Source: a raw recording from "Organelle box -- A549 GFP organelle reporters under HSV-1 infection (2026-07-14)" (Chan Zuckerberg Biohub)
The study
Live human A549 lung adenocarcinoma cells, each well carrying one GFP organelle marker, were left uninfected or infected with mCherry-tagged herpes simplex virus 1 at MOI 3 and imaged by spinning-disk confocal every 3 h.

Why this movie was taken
It is one of 18 uninfected fields for this marker, to compare with 32 infected fields; nobody chose it for what it shows. Top left: GFP, labelled ATG101 (autophagosome formation sites), but the archive's name is doubtful: the pattern matches EDC4 (P-bodies) on other plates, so two lines may have been swapped. Top right: label-free phase, one plane. Bottom left: viral mCherry channel, one plane; no virus was added here. Bottom right: Hoechst (DNA), one plane. Seven frames, at 0, 3, 6, 9, 12, 15 and 18 h after virus was added to the infected wells; 0.351 µm per pixel. GFP is a maximum projection that may not span the cells' whole depth. Fluorescence is shown with gamma 0.7 and fixed contrast; the brightest parts can saturate. Bleaching, drift and focus are uncorrected. Cells can move, divide or detach unseen between frames.

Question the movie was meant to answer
Without virus, how do the GFP pattern, cell shape, cell number and nuclei behave over 18 h, as a baseline for infected wells?

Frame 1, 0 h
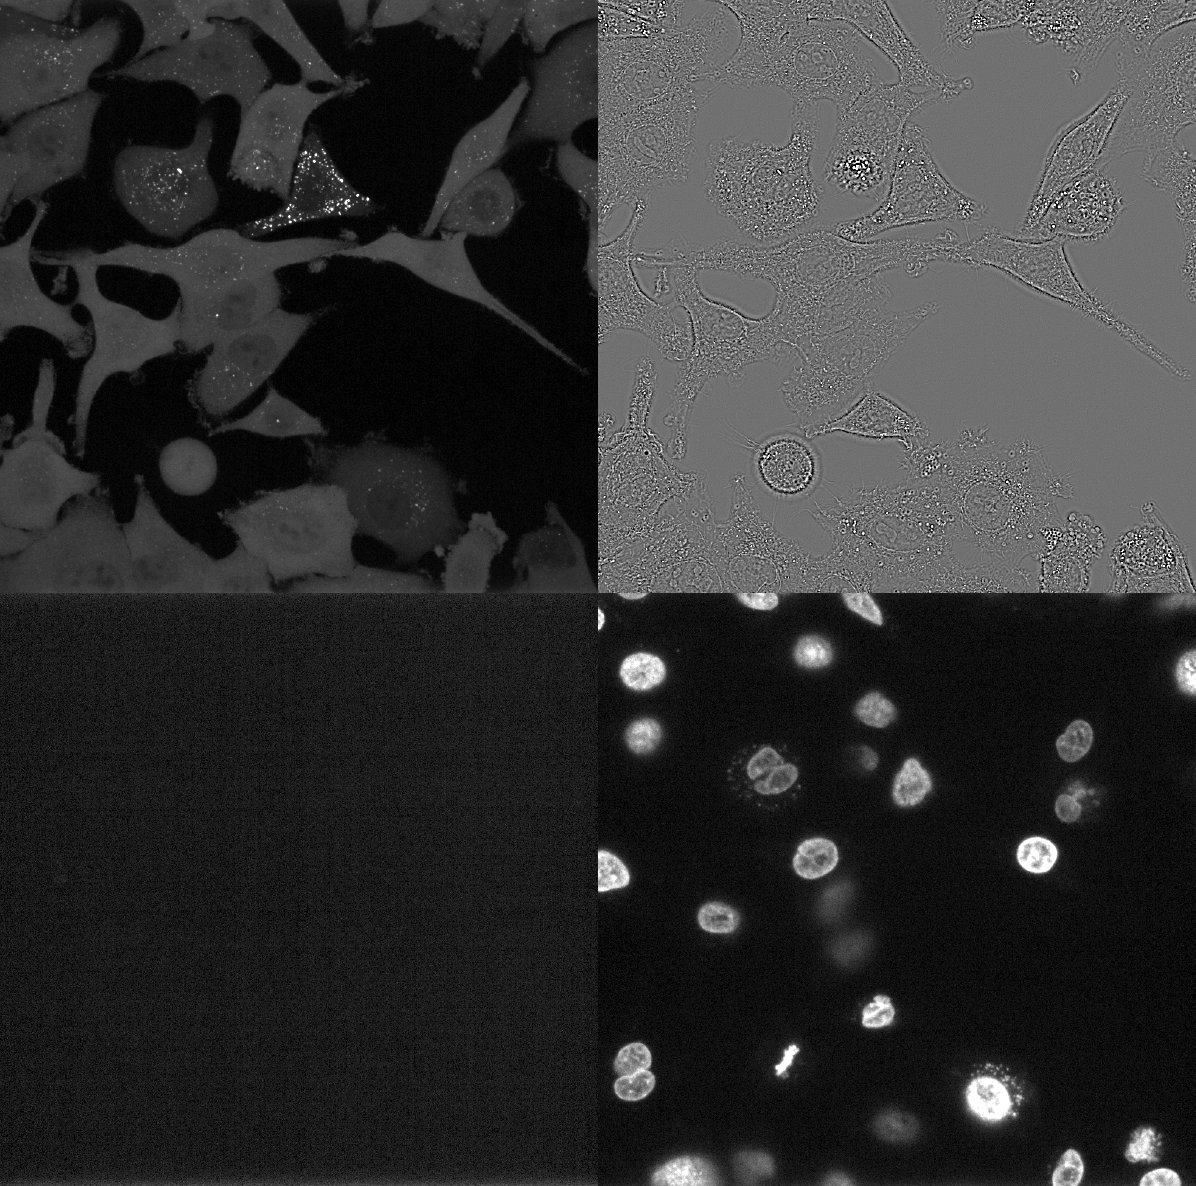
These are A549 lung epithelial tumour cells growing without virus, a cycling population whose flattened, migratory cells leave almost half of the substrate open. Each carries a GFP-tagged protein split between a soluble cytosolic pool and small foci. If the tag is ATG101, part of the ULK1 complex, foci would mark sites where autophagosomes begin. If it is EDC4, an mRNA-decapping scaffold, they would be P-bodies, condensates of untranslated mRNA and decay factors. This frame cannot decide between them. The field sets the baseline for how foci, shape, number and nuclei vary without HSV-1, and the viral channel is accordingly empty.

At the start the population is healthy but heterogeneous. Most cells hold diffuse GFP with anything from a few to a few dozen small foci, whereas one small triangular cell is packed with bright ones and a binucleate neighbour has many. One cell is in mitosis: it has rounded up, its chromosomes form a compact bar, a metaphase plate seen edge-on, and its GFP is smooth. P-bodies are known to dissolve before mitosis and re-form at its end (PMC3534667), and omegasome markers show autophagy initiation repressed in mitosis (PMC7138195; disputed in PMC7282624), so either identity fits. A few cells, including the binucleate one, show Hoechst specks around the nucleus, probably dye or autofluorescence in lysosomes; these cells also have GFP foci, so some of those could be lysosomal. A few blebbed cells suggest background stress, and one near the lower right, granular and GFP-poor with ragged Hoechst, is probably already dying.

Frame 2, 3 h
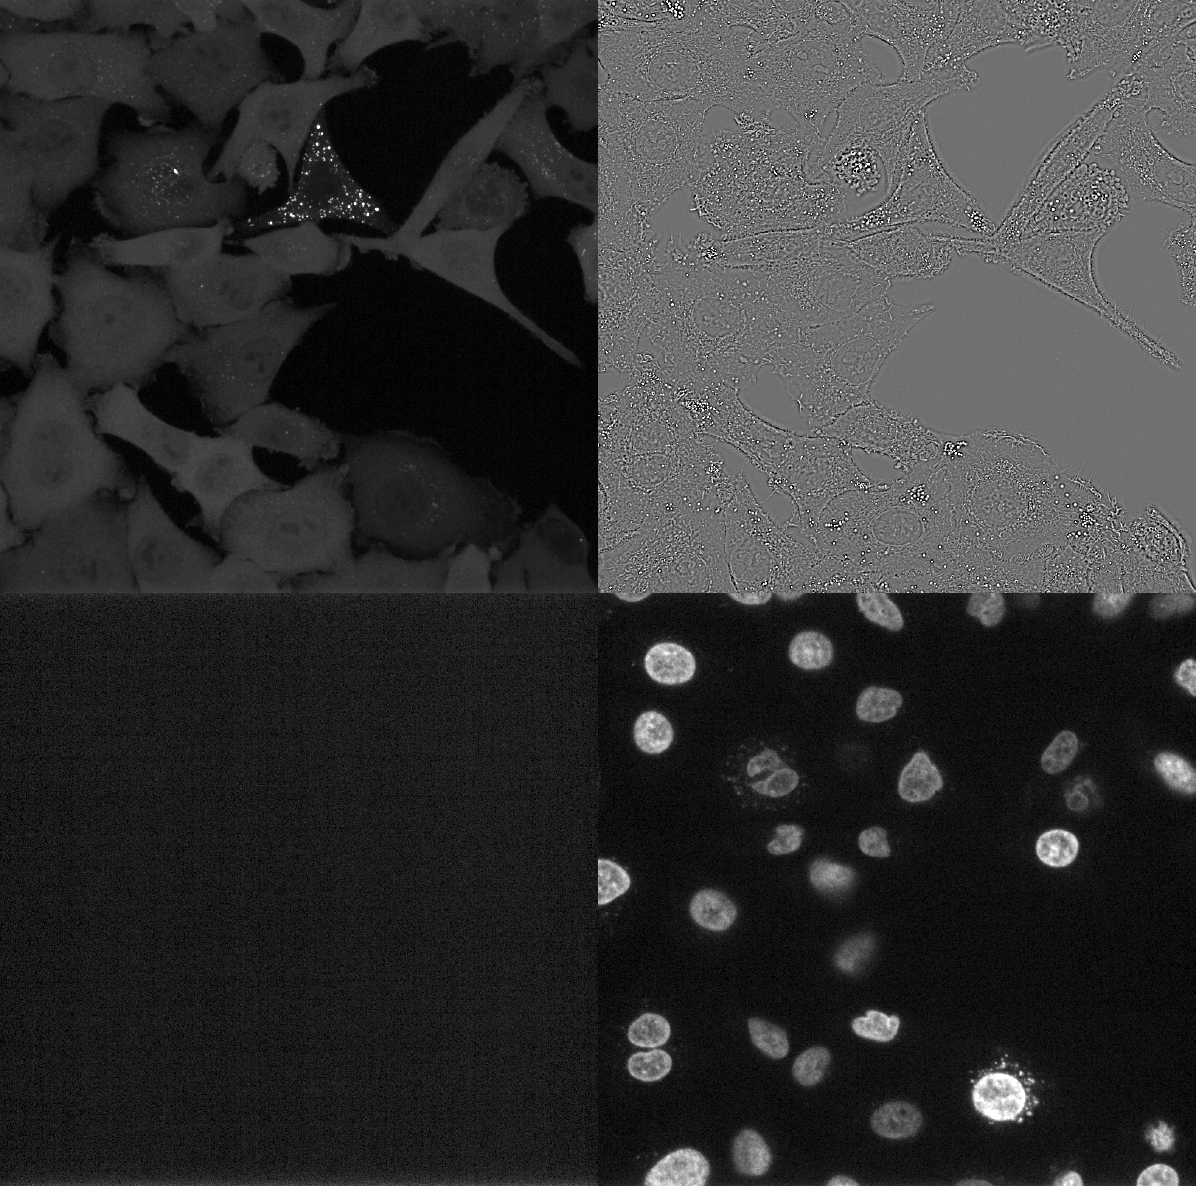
The main change in the GFP pattern is a loss of foci across most of the population. Outside the focus-packed cell, their density falls by at least half, even when each focus is judged against its own cytosol, while the triangular cell stays as packed as before. The binucleate cell keeps a thinner cluster. A shared early trigger, such as recovery from handling and medium change at the start, is a guess; a shift in focus could add to the fall. High focus load is therefore a cell-specific state lasting hours, whereas ordinary foci are labile.

Diffuse GFP also drops by about a quarter, but cells spread from 55% to 70% of the field and field-total GFP barely falls, so thinning probably explains most of it, with some bleaching possible. Neighbouring cells have extended over much of the open substrate on the left, probably by lamellipodial spreading.

The metaphase cell has finished mitosis: two smaller, decondensed nuclei now sit side by side where its chromosome plate was, and the daughters have flattened back onto the substrate. Their GFP is still mostly diffuse, so exit from mitosis has not produced obvious foci by this time. A second division probably happened entirely between frames, because one large nucleus in the central elongated cell has been replaced by two small, indented nuclei in separate spindle-shaped cells.

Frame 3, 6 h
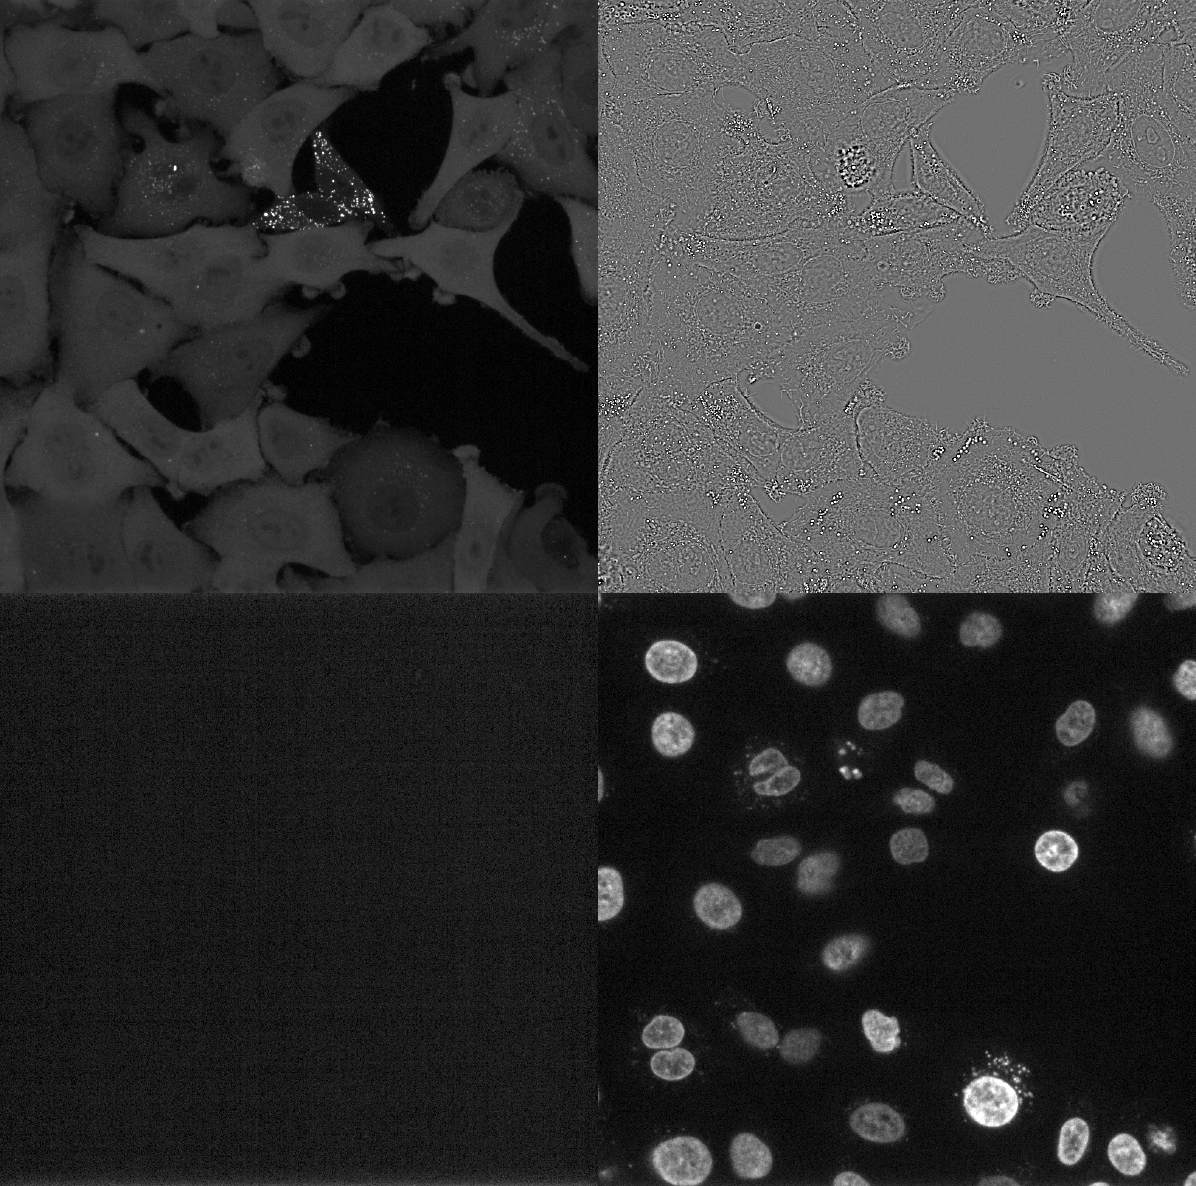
The focus-packed cell has divided, and both daughters carry its unusual state. Its single large nucleus is replaced by two small ones, each in a slim cell body still touching its sister and crowded with bright GFP foci. Either the foci passed through mitosis and were shared out, or they dissolved and re-formed within 3 h; mitosis itself fell between frames. Ordinary P-bodies dissolve at mitosis, and daughters start with fewer and keep no memory of the mother's number (PMC3534667), so this inheritance suggests aggregates, vesicles or a heritable cause. The cytosol between the foci is only about half as bright as in neighbouring cells and the foci hold roughly half of the lineage's GFP, so the state looks like a shift of protein into foci rather than simply much higher tag expression. It does not settle ATG101 versus EDC4.

The central pair's nuclei have lost their indentations and their cells have flattened and broadened, which supports the earlier inferred division. Other cells keep spreading, narrowing the upper gap, while some free edges carry rounded blebs or ruffles.

Beside the new daughters, the blebbed, rounded cell now holds bright Hoechst clumps where a faint nucleus lay, probably apoptotic fragmentation, although focus could contribute. The ragged, dying cell at the lower right is now a sharply bounded, GFP-poor body against a spreading neighbour, which may be engulfing it. Baseline therefore includes both division and occasional virus-independent death.

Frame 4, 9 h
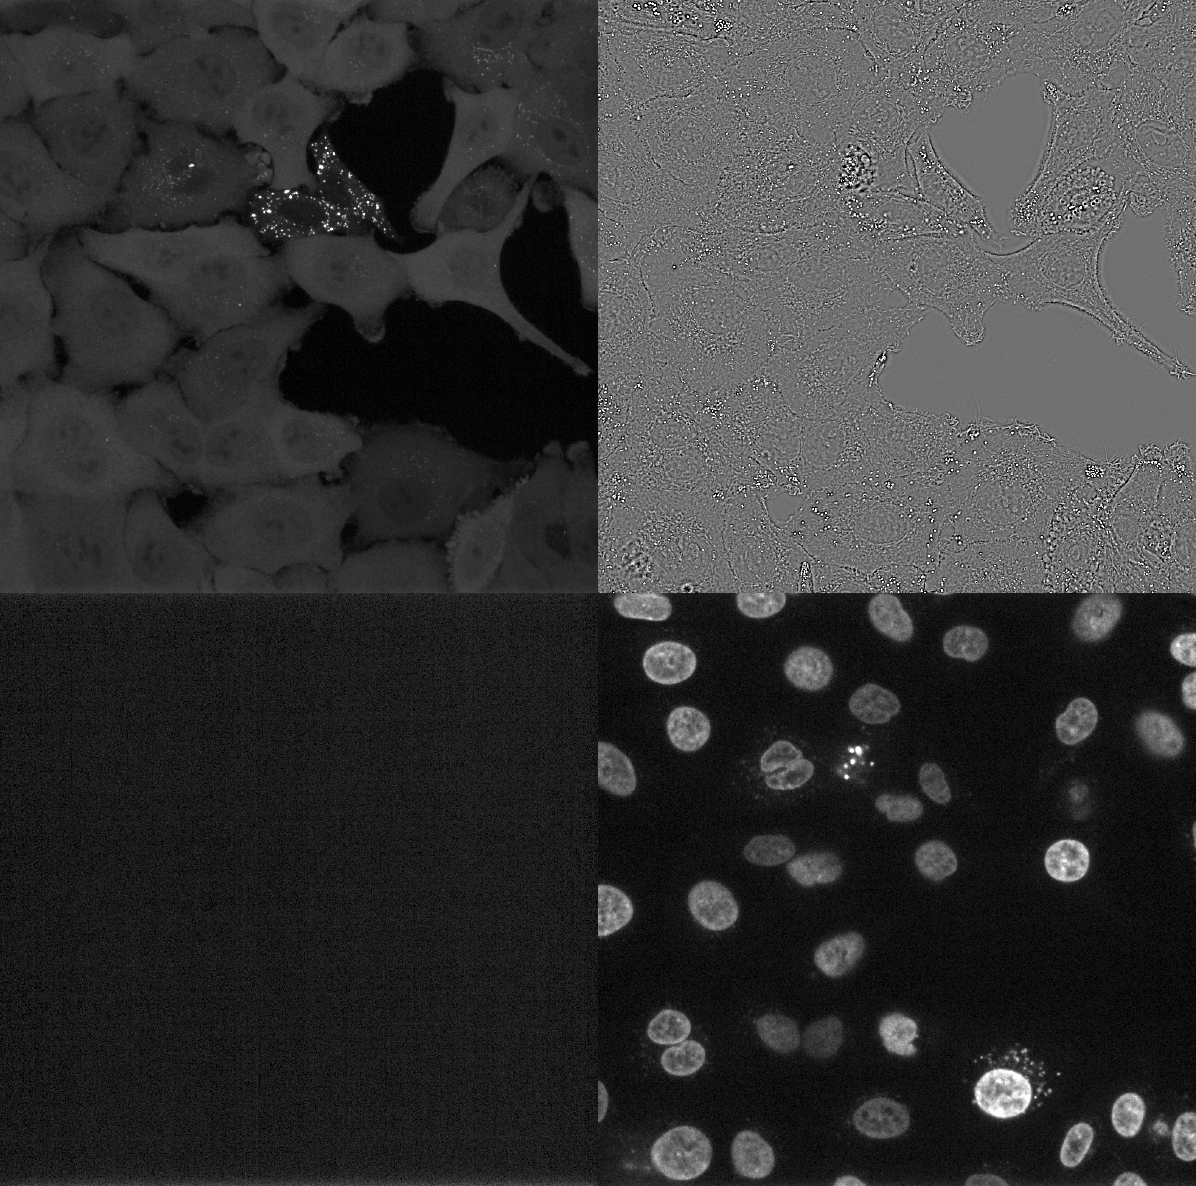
The surviving cells are now mainly spreading and rearranging rather than visibly dividing: no mitotic plate or convincing new sister pair appears, and nuclei new at the field margins could simply have moved in. Along the lower open space, cells broaden and push blunt protrusions over the substrate, and the small lower-left opening has nearly closed, consistent with actin-driven spreading and tighter cell packing.

Both focus-packed daughters remain full of bright GFP foci, and one has broadened as it re-spreads. Their foci therefore outlast the early post-division period, favouring a stable, cell-specific state over a brief mitotic effect; individual foci could still turn over. The binucleate cell also keeps its foci.

The dying cell beside the daughters still holds compact, bright Hoechst fragments within a granular remnant. Their persistence supports apoptosis over a focus effect, and shows that dead cells can linger for hours without virus.

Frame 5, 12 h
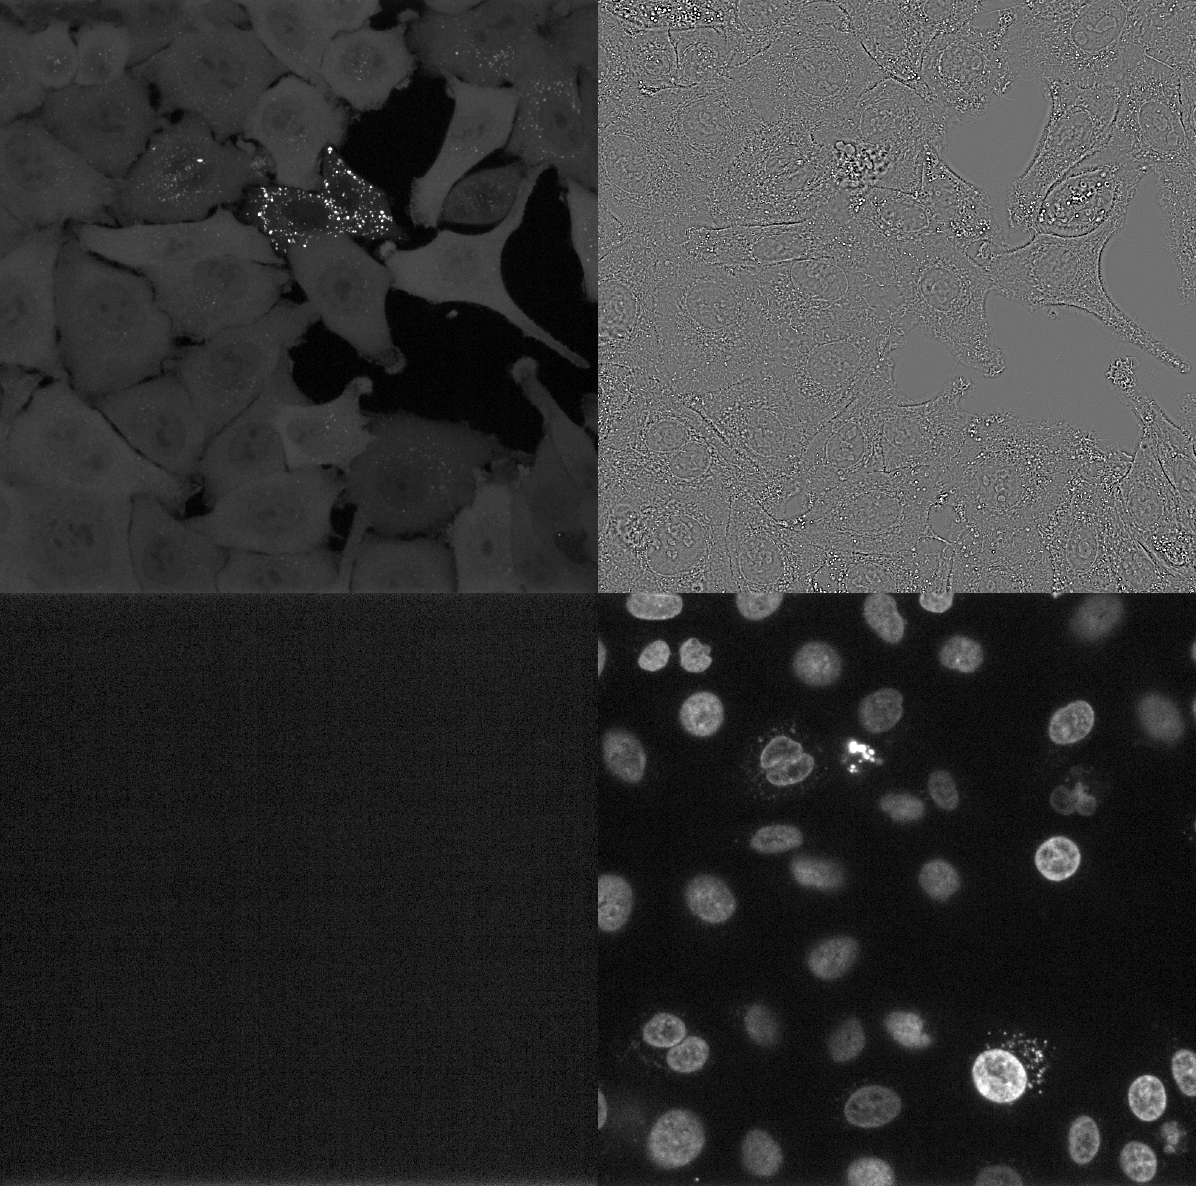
The population has resumed visible proliferation: near the upper left edge, one large nucleus has been replaced by two small ones, one deeply notched, in adjacent compact cells. They are probably sisters that divided between frames and are still rebuilding and reshaping their nuclei, as the central pair did earlier. Their GFP is mostly diffuse, with a small cluster of foci in one, so division alone does not create the focus-packed state. That state persists in the older focus-rich daughters, now broader and still touching at least 6 h after their division was detected.

Migration has shifted from broad, blunt spreading toward polarised extension. The central cell elongates into the lower gap, while another cell entering from its right side sends out a long process with a swollen tip.

The apoptotic remnant is now a cluster of vesicles with more compacted Hoechst fragments, supporting continued breakdown. The vacuolated cell on the right again shows its faint, lobed nucleus, which was already lobed beside large vacuoles at 0 and 3 h. This is therefore a chronic abnormality rather than new degeneration, and its fainter look at 6 and 9 h was probably focus.

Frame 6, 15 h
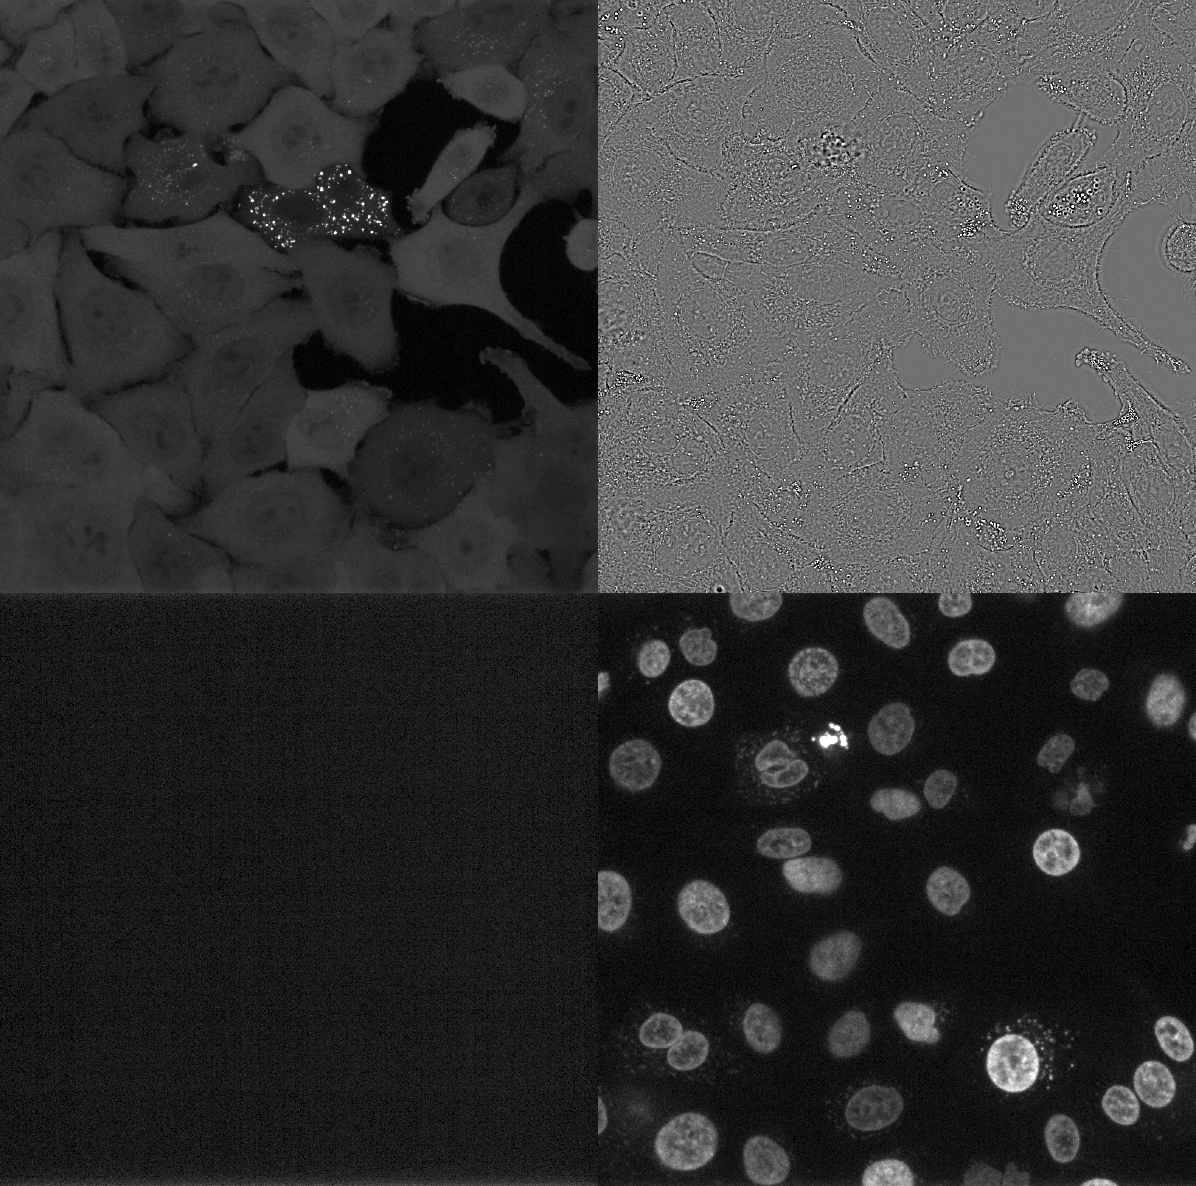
The population is still dividing. Beside the upper gap, one elongated cell with a single large nucleus has become two compact cells with small nuclei, most likely sisters from a mitosis between frames. Their GFP is brighter than in most neighbours but almost free of foci, as expected if newly divided cells are still thick and incompletely re-spread. At the right edge a rounded cell has appeared with a compact, irregular Hoechst mass, probably mitotic, though it is cut off by the margin.

The upper-left sisters have flattened and both nuclei have grown by roughly a fifth, which supports their inferred division, although the notched one keeps its notch, so smoothing after mitosis is not guaranteed within 3 h. A nucleus near the top now looks cleft within one cell, which could be a fold, two nuclei or simply sharper focus on the notch it already had.

The focus-packed daughters stay loaded, now at least 9 h after their division was detected. The central cell's elongated front has broadened, while the neighbouring process bends into the gap, so protrusions remain dynamic. The apoptotic remnant near them has shrunk but persists, whereas the GFP-poor dying body at the lower right, still present at 12 h, has gone, either cleared by its neighbours or moved out of view.

